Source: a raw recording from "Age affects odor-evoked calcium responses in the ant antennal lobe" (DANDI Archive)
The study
The authors image odour-evoked calcium in the antennal lobe of living clonal raider ants (Ooceraea biroi), comparing workers about two weeks old (nurse-like) with workers about two months old (forager-like). Ants received one of five general odorants, one of two alarm pheromones, or the paraffin oil solvent.

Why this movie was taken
It is one of many recordings in that collection, not chosen for what it shows. A 60-day-old worker is given 48% 4-methyl-3-heptanone (alarm pheromone), triggered from 2.4 to 7.4 s. GCaMP6s reports calcium in Orco-positive olfactory sensory axons in the glomeruli. Two-photon, right antennal lobe; up is lateral, right anterior, though the picture may be rotated or mirrored. Top row: mean of 4 planes 25-70 µm deep; bottom: 85-130 µm. Left: fluorescence. Right: dF/F against the first 3 volumes (dark grey none, brighter a rise, black a fall). 40 volumes, 1.21 s apart, 0 to 47.18 s; pixel 0.385 µm. Only 8 of 33 planes are used, so other glomeruli are missed. Planes are aligned in x and y only; depth shifts can cause flicker or mottling, and bleaching can cause slow dimming.

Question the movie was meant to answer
Does calcium in the antennal lobe change around the pheromone stimulus, and if so where, when and for how long?

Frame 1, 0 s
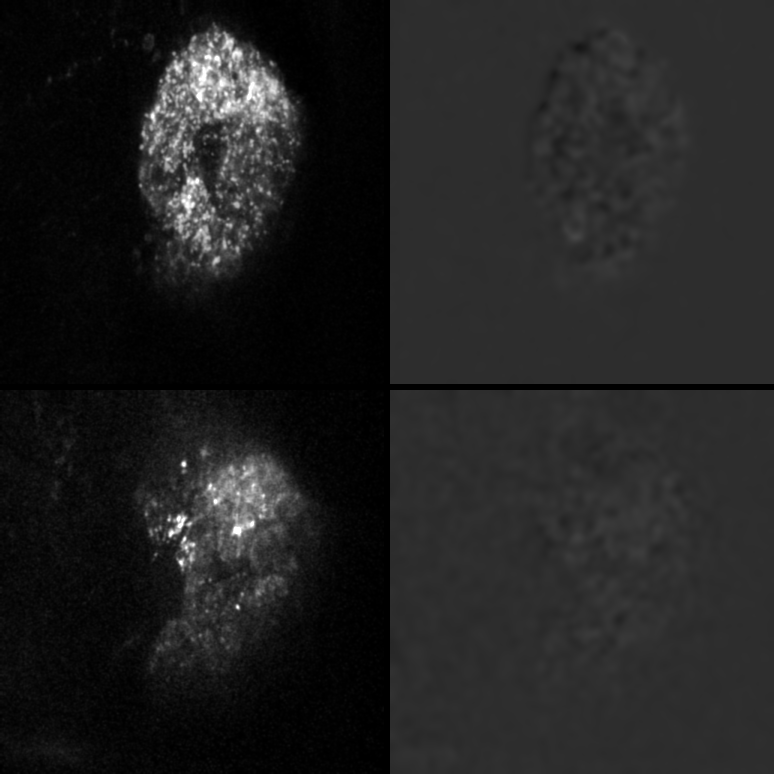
The antennal lobe is the ant's first olfactory relay, and here we see only its sensory input. In ants and other insects, each olfactory neuron in the antenna typically uses one odorant receptor together with the co-receptor Orco, and axons from neurons sharing a receptor converge on a glomerulus. Odour binding depolarises the neuron, spikes reach its terminals, and calcium enters there to drive transmitter release onto projection neurons and local interneurons. GCaMP6s follows that presynaptic calcium, with a decay slow enough to outlast brief firing. The pheromone will test which glomeruli, if any, receive alarm input in this forager-aged worker; earlier ant work suggests that alarm odours recruit only a few.

The lobe is now at rest, before the trigger. Densely packed, punctate sensory endings fill an oval shell in the shallow planes, around a dim core probably poor in labelled terminals. The deeper endings look fainter and more diffuse, partly from light scattering, with a few bright clusters that could be axon bundles or strongly labelled endings. This brightness mixes GCaMP amount with resting calcium, so it does not mark activity. The dF/F is nearly flat with fine mottling, as expected within the baseline volumes, and no glomerulus stands out.

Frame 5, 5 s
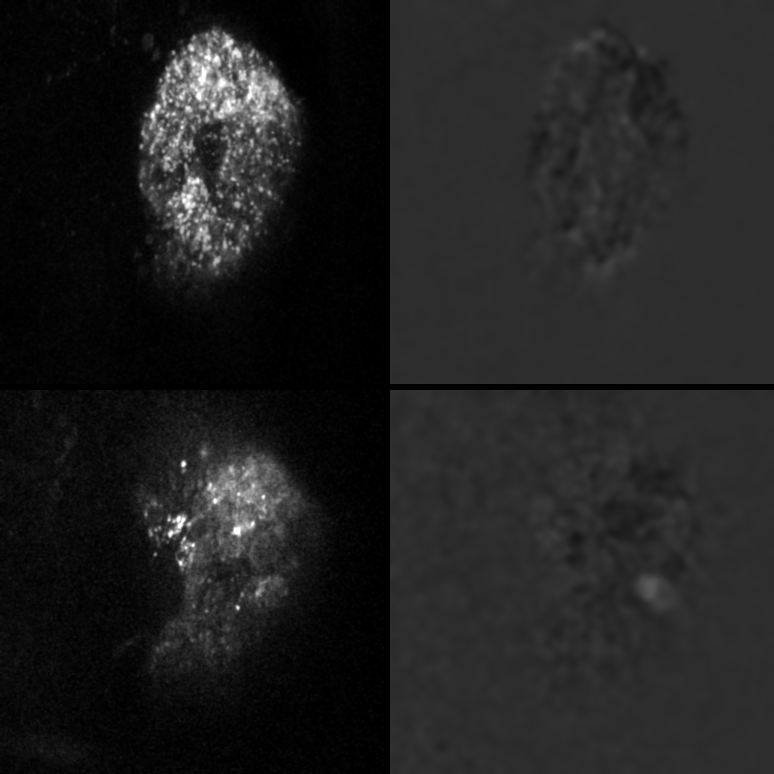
Sensory axons converging on a small part of the deep lobe have begun to respond during the pheromone pulse. Calcium there was near baseline at 2 s and at most faintly raised at 4 s, then rose clearly by 5 s in a compact, roughly glomerulus-sized patch near the edge of the deep lobe. Its endings also brighten in the raw fluorescence. The two-second lag after the trigger probably combines odour travel to the antenna with GCaMP6s rise time, so it is not a neural latency.

Such a confined rise suggests that receptors tuned to 4-methyl-3-heptanone are driving one glomerulus, with presynaptic calcium entry passing the signal on. The patch has a brighter and a dimmer part, so two neighbouring glomeruli remain possible. The shallow endings show no comparable focus; their light and dark rims fit a slight tissue shift. The dark patches in the deep lobe could be the same, so they are weak evidence for inhibition.

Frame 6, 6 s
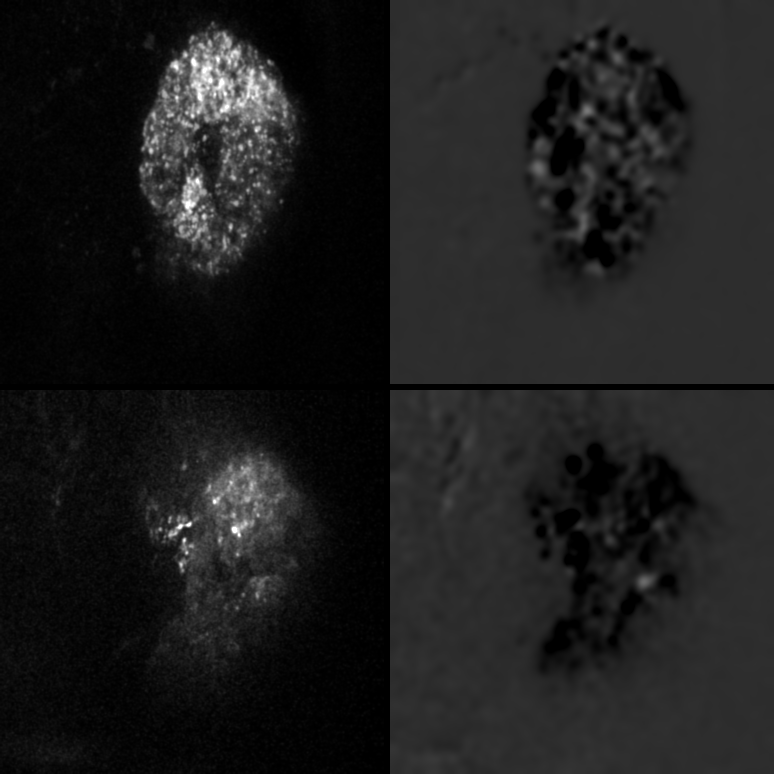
The whole antennal lobe has probably moved in depth within about a second, so most of the new dF/F pattern does not report calcium. Individual endings in the shallow lobe are replaced by a different set of puncta, several bright deep clusters vanish or change shape, and a faint strand outside the lobe shows paired light and dark edges. Sensory axon terminals cannot rearrange that fast, and genuine inhibition should dim endings without swapping them. The ant may have moved its antennae or head muscles, or pumped its gut or haemolymph. Movement during the pheromone pulse could be part of an alarm reaction, but one event cannot show that.

The responding deep patch stays above baseline while its surroundings fall, so its axons probably still hold raised calcium. Its smaller bright area and dark neighbour cannot be read as decay, or as one of two glomeruli switching off, because the imaging planes now probably cut through it differently.

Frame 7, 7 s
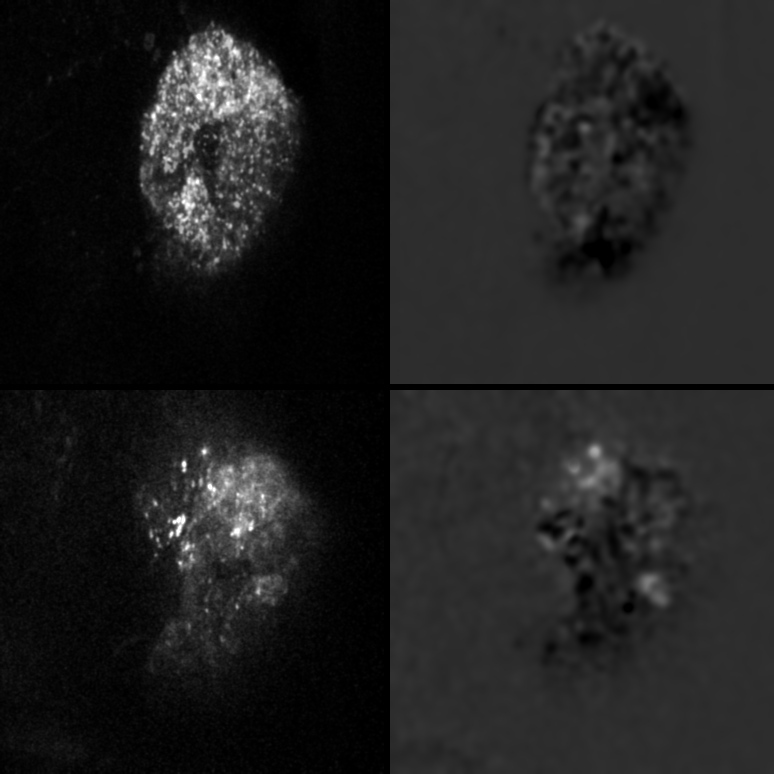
The lobe has only partly settled back toward its earlier depth, and the sensory axons in the responding deep patch hold raised calcium as the pheromone pulse ends. The shallow puncta and deep clusters recover part of their earlier pattern, and most of the dark dF/F has faded, which supports movement over widespread inhibition at 6 s. Both parts of the patch are now about 25-30% above baseline. In the raw fluorescence its endings form one rounded profile about 12 µm across, with a brighter cluster at one edge. The dark neighbour at 6 s was therefore probably displaced tissue, and one unevenly labelled glomerulus is more likely than two.

A second rise appears at the nominally lateral edge of the deep lobe, where bright puncta have returned beside a more diffuse area. A later-recruited glomerulus could do this, but these puncta had vanished during the shift, so incomplete return in depth is at least as likely. The dark patch near the shallow lobe's nominally medial end probably has the same cause. The one at its nominally anterior-lateral margin, about 20% below baseline, is less certain, because endings there were already slightly dimmer at 5 s, before the shift.

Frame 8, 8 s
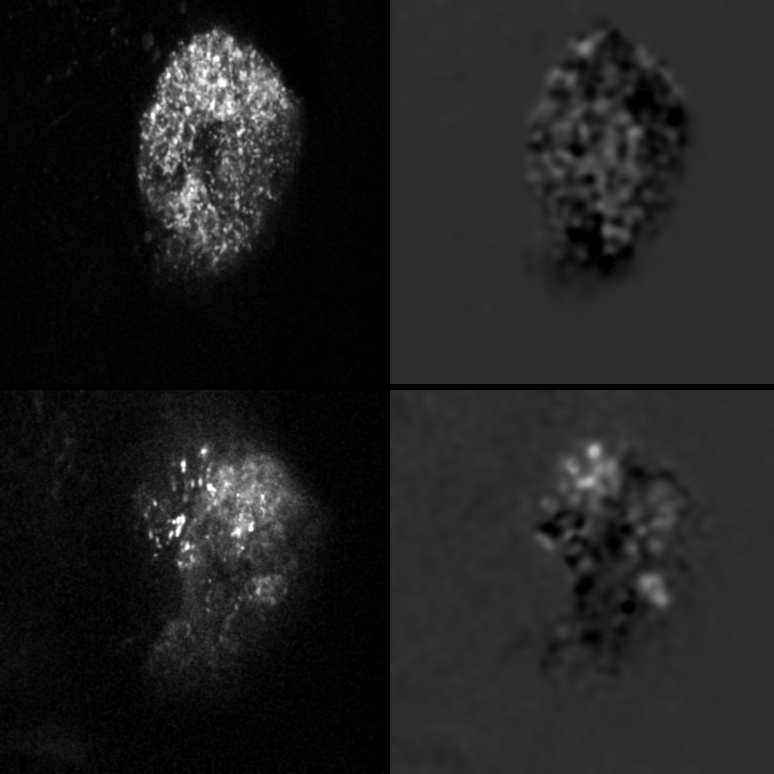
The sensory axons in the responding deep patch are still gaining calcium about a second after the trigger should have ended. The patch rises from about 25-30% above baseline at 7 s to about 35%, and becomes more even across its two parts. GCaMP6s decay cannot produce a rise, so calcium is probably still entering, perhaps because pheromone clears from the antenna with a delay; a small depth change could contribute.

The rise at the deep lobe's nominally lateral edge also persists and is slightly stronger. A second, slower glomerulus is therefore still possible, but a lasting depth offset in these bright puncta would look similar. A decline while the puncta stay in place would favour calcium.

The shallow endings have shifted again: their mottling is rearranged, and light and dark spots lie side by side at the margin opposite the nominally lateral edge. The deep endings barely change, so the tissue probably deformed unevenly or moved partway through the volume. No shallow glomerulus clearly responds.

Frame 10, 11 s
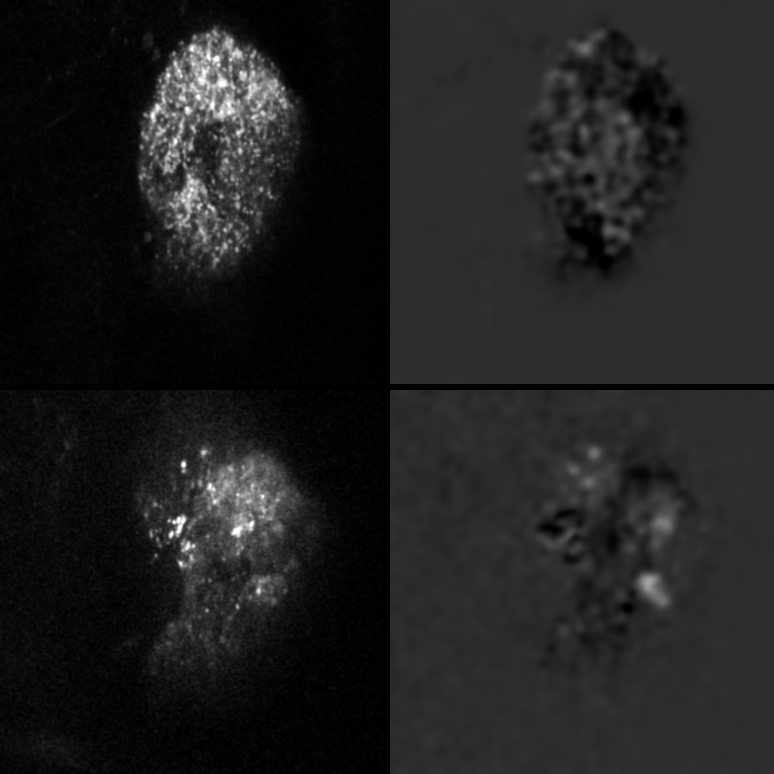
The sensory axons in the responding deep patch keep gaining calcium about 3.5 seconds after the trigger should have ended. The brighter part of the patch climbs from about 35% above baseline at 8 s to 42% at 10 s and about 50% at 11 s. GCaMP6s decay alone would dim it, so continued input is more likely, perhaps because concentrated pheromone lingers around or within the antennal sensilla. The spike rate cannot be read from this: in Drosophila, axon-terminal calcium stays high during long odour stimuli, unlike firing at the antenna, which adapts (PMC6581506). A small depth change could also contribute.

The rise at the deep lobe's nominally lateral edge holds to 10 s, then drops sharply within one volume. Some puncta stay in place as they dim, which would fit falling calcium, but others fade out while dark patches elsewhere vanish, so renewed movement is the likelier cause.

Endings at the nominally anterior side brighten step by step, from about 17% to 33% above baseline, into a small focus. This could be a weak, late input, but the dark rim beside it also fits displacement. The shallow endings stay displaced through 10 s and return only partly by 11 s, with no clear response.

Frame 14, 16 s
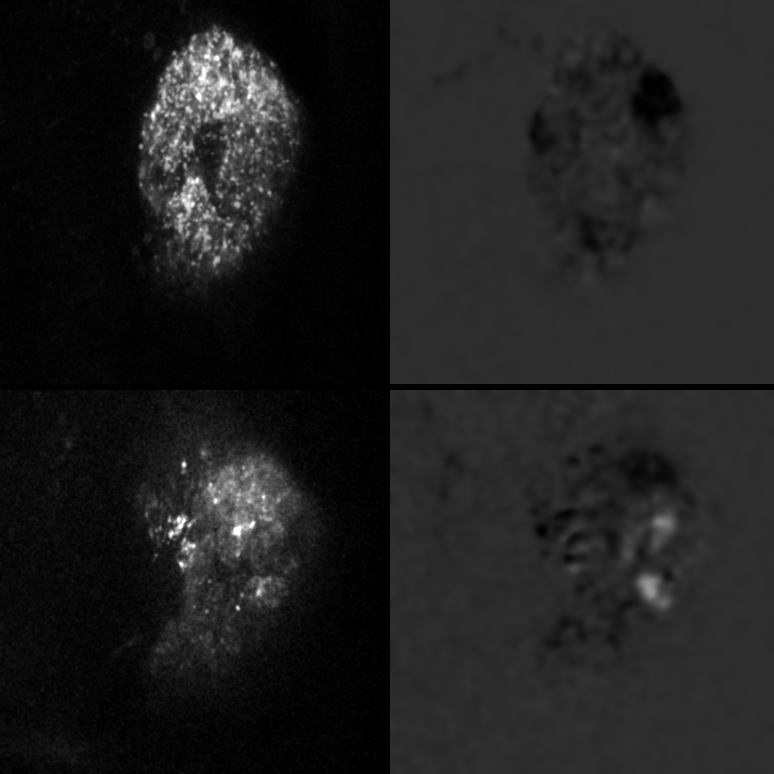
The response in the main deep patch's sensory axons reaches its peak in this interval, then survives the lobe's return close to its baseline depth. The brighter part is about 57% above baseline at 13 s and still near 50% at 16 s, more than eight seconds after the nominal offset. GCaMP6s decay cannot easily explain that, so prolonged input, probably from lingering pheromone, is favoured. The dimmer part weakens more in the last step, when the tissue realigns, so movement may have added to the peak.

The shallow mottling holds through 15 s, then flattens within one volume as the puncta regain their resting layout. The rise at the deep lobe's nominally lateral edge grows to 13 s, weakens, and vanishes in that same step, so it was mostly displaced tissue rather than a slow glomerulus. The nominally anterior focus instead survives and becomes more compact, which strengthens the case for a second, weaker responding glomerulus, though depth error remains.

The dark patch at the shallow lobe's nominally anterior-lateral margin also keeps its depth, about a quarter below baseline, and now stands out as a compact area, with a weaker one at about the same place in the deep planes. Displacement explains this less well than lowered presynaptic calcium, although residual deformation or local shadowing remains possible.

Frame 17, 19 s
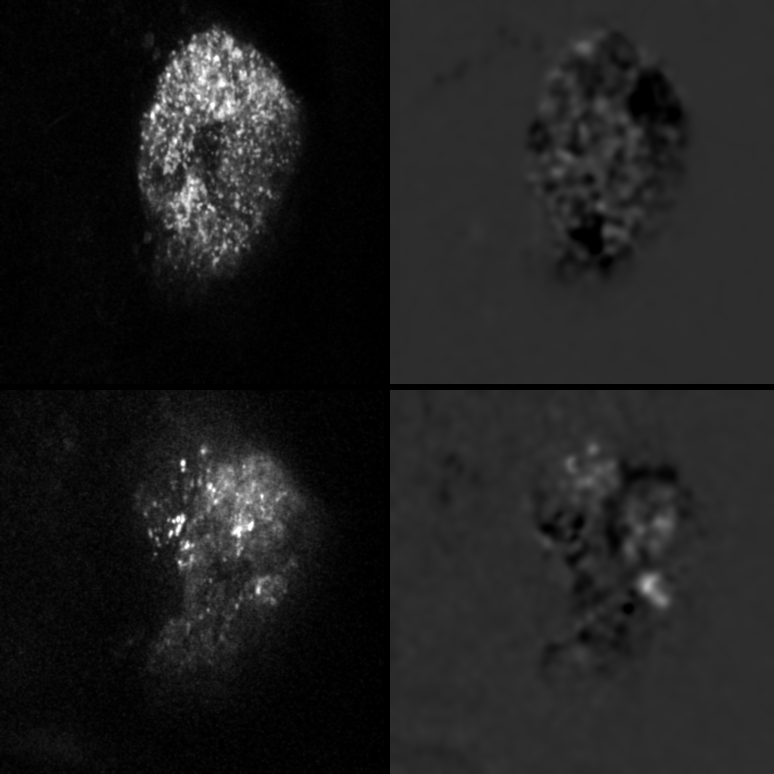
The lobe holds its near-baseline position through 17 s, then drifts away again over the next two volumes, a slower shift than the jump at 6 s. Mottling returns across the shallow endings just as the rise at the deep lobe's nominally lateral edge reappears. Their linked return supports displaced puncta, rather than odour input, as the source of that rise. Slow muscle tension or haemolymph pressure could be moving the brain.

The sensory axons in the main deep patch still hold raised calcium almost 12 seconds after the nominal offset. The brighter part stays about 45-55% above baseline throughout, on a plateau, while its outline narrows as the tissue shifts, so this is not evidence of decay. Continued input is still favoured.

The nominally anterior focus stays compact at 17 s, but then sits within a broader, rounded rise bordered by a sharper dark rim. A weak second input remains possible, but the broadening is probably displacement. The dark patch at the shallow margin keeps almost the same depth and extent as the mottling around it returns, unlike the tissue known to be displaced. That fits a local calcium fall, although lasting deformation or shadowing is not excluded.

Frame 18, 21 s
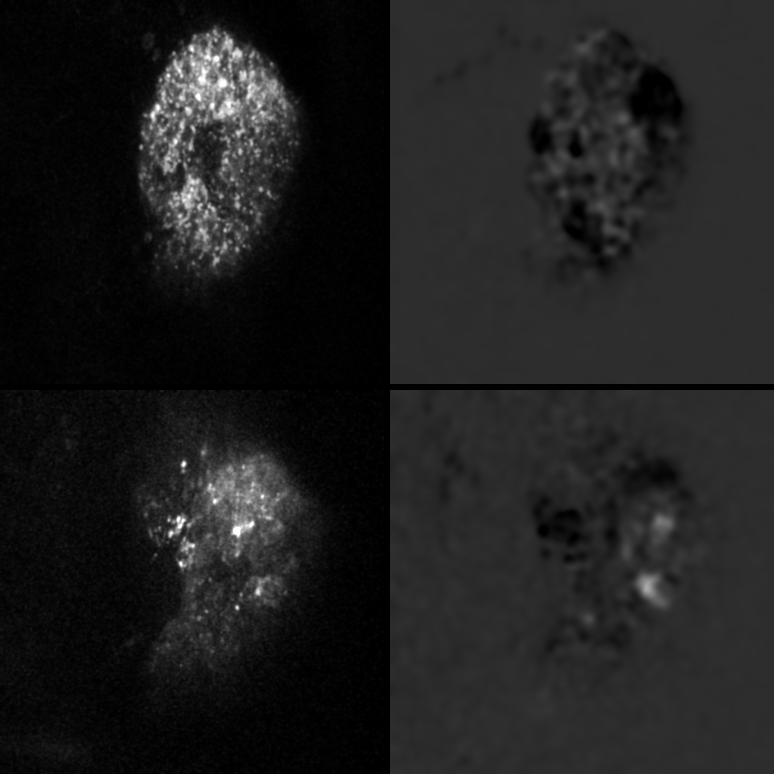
The deep lobe has moved back toward its baseline depth, while the shallow lobe stays displaced, so the tissue is probably deforming unevenly. A deep punctum missing at 19 s has returned, just as the rise at the nominally lateral edge disappears. That edge has now lost its signal twice when the tissue realigned, so it is very unlikely to be an odour-driven glomerulus.

The nominally anterior focus instead survives, and the broad rise around it shrinks to a compact spot. This repeats its behaviour at 16 s and supports a second, weaker sensory input. The main patch keeps its two-part shape but is slightly dimmer, more than 13 s after the nominal offset. Its axons still hold raised calcium, and this small drop could be either the start of decay or the change in depth.

Rounded dark patches at the shallow margin, and dark areas in the deep lobe, persist or deepen. Lower presynaptic calcium is possible, but the shallow mottling shows that displacement still contributes.

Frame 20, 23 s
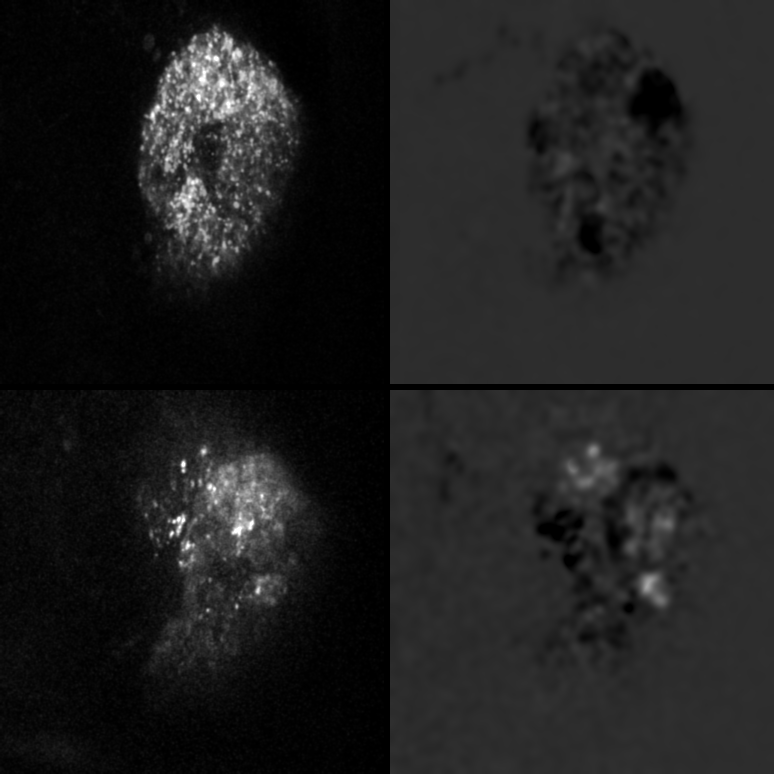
The deep lobe is slipping out of its baseline position again, while the shallow lobe settles slightly, so the tissue is still deforming unevenly. The rise at the deep lobe's nominally lateral edge returns faintly at 22 s and clearly at 23 s, as nearby puncta brighten and the central bright cluster changes shape. This third appearance with movement again argues against odour input there.

The sensory axons in the main patch still hold raised calcium almost 16 seconds after the nominal offset. The patch holds at 22 s, then looks slightly smaller and dimmer, but that step coincides with the shift, so decay remains unproven. The nominally anterior focus again weakens and spreads into a mottled area with dark edges, so its strength cannot be judged now.

The largest dark patch at the shallow margin stays sharp as the mottling around it fades. This makes a real local fall in presynaptic calcium somewhat more plausible than at 19 s, although local deformation or shadowing could also explain it.

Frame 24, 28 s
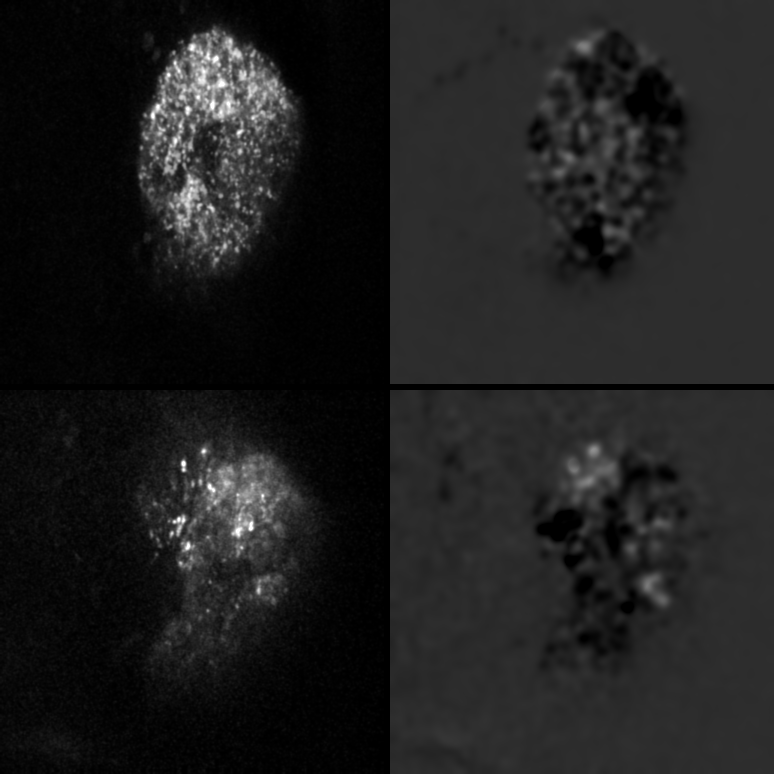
Calcium in the main deep patch's sensory axons is now probably falling. The brighter part drops from about 47% above baseline at 23 s to 45% at 24 s, 36% by 27 s and 27% at 28 s, about 20 seconds after the nominal offset. The surrounding lobe at 27-28 s sits much as it did at 23 s, so displacement alone explains the loss poorly. Waning pheromone or receptor adaptation could reduce the input this gradually; bleaching may add a little.

The rise at the deep lobe's nominally lateral edge vanishes at 24 s, one volume before the shallow mottling flattens, and both return by 27 s. The link with movement holds, but the two depths do not move in step. The nominally anterior focus stays faint and diffuse even at 25 s, when the shallow lobe is nearly aligned, so this possible second input is probably fading too.

The shallow margin's dark patch outlasts that realignment, keeping a local calcium fall possible. Deep dark areas also persist, so lasting deformation or bleaching remains an alternative.

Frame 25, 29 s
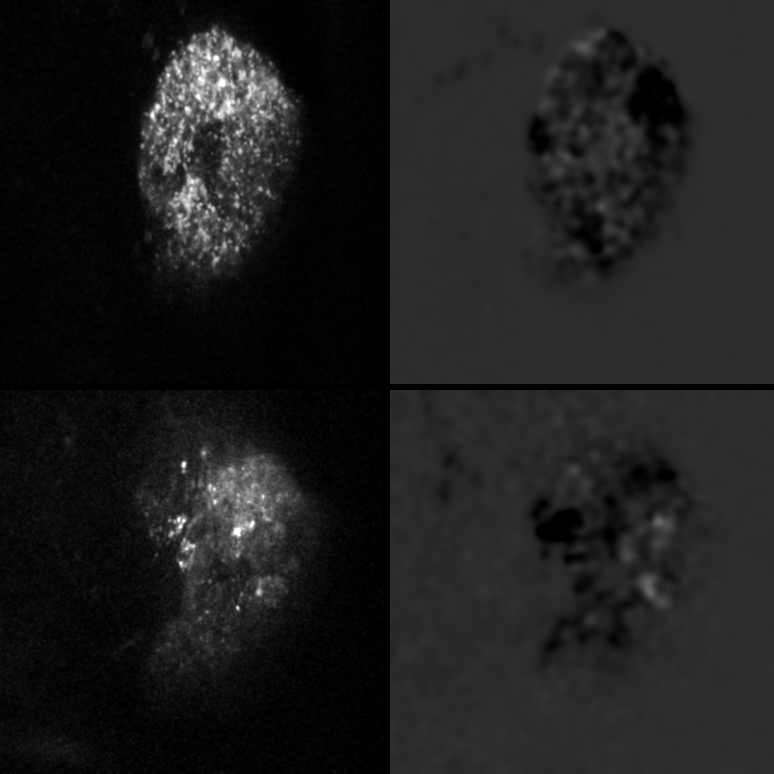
Calcium in the main deep patch's sensory axons keeps falling as the lobe swings back toward its baseline depth within one volume. The brighter part drops from about 27% above baseline at 28 s to 21%, and the dimmer part halves to about 10%. The surrounding lobe now sits much as it did at 16 and 21 s, when the brighter part was near 50%, so most of this loss is a real fall. Almost 22 seconds after the nominal offset the patch is still above baseline, which fits pheromone that lingers but is running down.

The rise at the deep lobe's nominally lateral edge nearly disappears as its puncta fade and the shallow mottling softens, again tying it to displacement. The nominally anterior focus instead gathers into a more compact, slightly clearer spot, about 16% above baseline. That is half its strength at the 16 s realignment, so this possible second input is probably fading alongside the first.

The dark patch at the shallow margin becomes larger and more solid as the mottling fades, while another at the opposite end shrinks. The first could be a real local calcium fall, but the lobe is not fully realigned, so uneven deformation remains possible.

